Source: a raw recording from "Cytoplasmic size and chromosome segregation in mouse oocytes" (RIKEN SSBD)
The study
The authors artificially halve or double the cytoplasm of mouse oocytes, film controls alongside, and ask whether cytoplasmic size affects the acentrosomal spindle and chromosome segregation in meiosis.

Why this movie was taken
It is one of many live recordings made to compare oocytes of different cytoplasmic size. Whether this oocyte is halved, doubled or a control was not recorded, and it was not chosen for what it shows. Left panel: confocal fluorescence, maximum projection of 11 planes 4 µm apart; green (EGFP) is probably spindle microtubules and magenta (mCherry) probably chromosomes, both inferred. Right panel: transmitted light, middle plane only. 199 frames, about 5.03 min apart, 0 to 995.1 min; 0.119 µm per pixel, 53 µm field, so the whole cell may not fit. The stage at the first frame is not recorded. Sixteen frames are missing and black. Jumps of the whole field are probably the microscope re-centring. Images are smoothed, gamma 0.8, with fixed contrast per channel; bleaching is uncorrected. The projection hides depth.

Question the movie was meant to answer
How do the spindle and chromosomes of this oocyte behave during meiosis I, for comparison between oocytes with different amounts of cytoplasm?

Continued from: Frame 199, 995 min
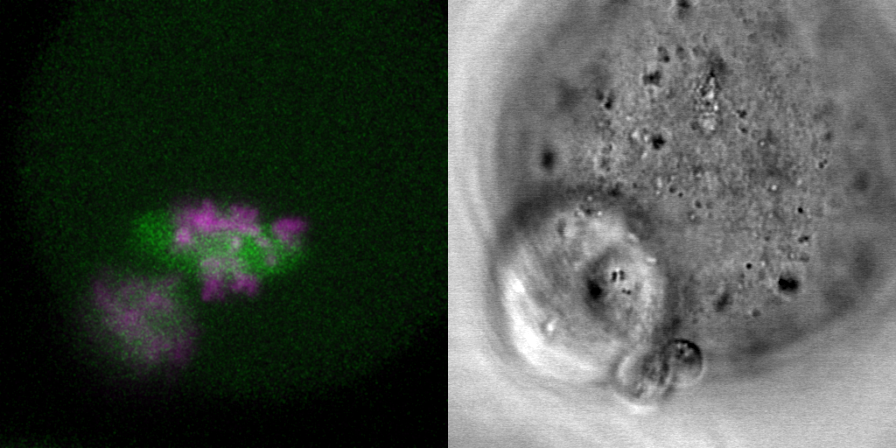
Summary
Meiosis I in mouse oocytes relies on a spindle built without centrioles: microtubules grow around condensed chromosomes, motors make the array bipolar, and kinetochore attachments align the bivalents until APC/C allows homologues to part. The movie follows two oocytes. The first starts with an intact germinal vesicle, loses it by 10 min, surrounds its chromosomes with microtubules by about 85 min and has a recognisable bipolar spindle by 201 min, without a plate, before leaving view after 256 min. Its neighbour, already in prometaphase when first seen, shows a near-metaphase plate by 352 min. For about 500 min its alignment improves and slips, while rolling or spindle tilt repeatedly mimics disorder. Compact plates appear at 432, 779 and 819 min. Cortical deformation follows at 864 min, probable anaphase onset at 869–874 min, and clearly separate chromosome sets, about 15 µm apart, by 880 min. Two cortical lobes, one over each set, give way to a single dome by 895 min. At 995 min one set lies in a polar body and the other on an early meiosis II spindle.

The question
Partly. A bipolar spindle persists for hours while bivalents congress slowly, with stragglers (377–422, 452, 492–508, 543, 598–613, 684 and 714 min), compact plates, then separation (869–880 min) and polar-body formation (995 min). Homologues separated about 14 h after the first oocyte's nuclear breakdown. Two other oocytes of the dataset separated theirs about 7.5–8 h after breakdown, but a third had not divided after more than 10 h. The neighbour's own breakdown was not seen, so its meiosis I cannot be timed. No single oocyte is followed throughout. Segregation accuracy and migration stay unresolved because depth is hidden. The projected width, about 57 µm against 72–75 µm in an apparently intact oocyte of the dataset, is roughly half the volume and suggests halved cytoplasm, but treatment is unrecorded. One movie cannot show a size effect.

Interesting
1. Bodies leave and rejoin the plate near a pole (377–508, 598–638 and 673–754 min). One or a few bivalents may have unstable attachments, perhaps prolonging checkpoint signalling. Confidence is moderate for misalignment and low for a single culprit or a delay. Test by tracking kinetochores in 3D with Mad2, and by inhibiting Mps1.

2. The anaphase spindle probably lay parallel to the cortex, with a lobe over each chromosome set (884 min), before one end was extruded; the polar body is about 19 µm wide beside a small oocyte, with small fragments next to it. If the spindle sets polar-body size, smaller oocytes may lose a larger share of cytoplasm; the fragments may reflect excess cortical contractility. Confidence is moderate for the lobes and low for the rest, from one cell. Test by measuring 3D volumes, spindle angle and length, and cortical myosin in halved, control and doubled oocytes.

3. Unlabelled bivalents look like parallel ridges when the spindle is side-on (583 min) and like rings when it is probably end-on (568 min). This could report spindle orientation without fluorescence, avoiding false misalignment calls. Confidence is moderate. Test by matching transmitted-light and chromosome stacks, with kinetochores labelled.

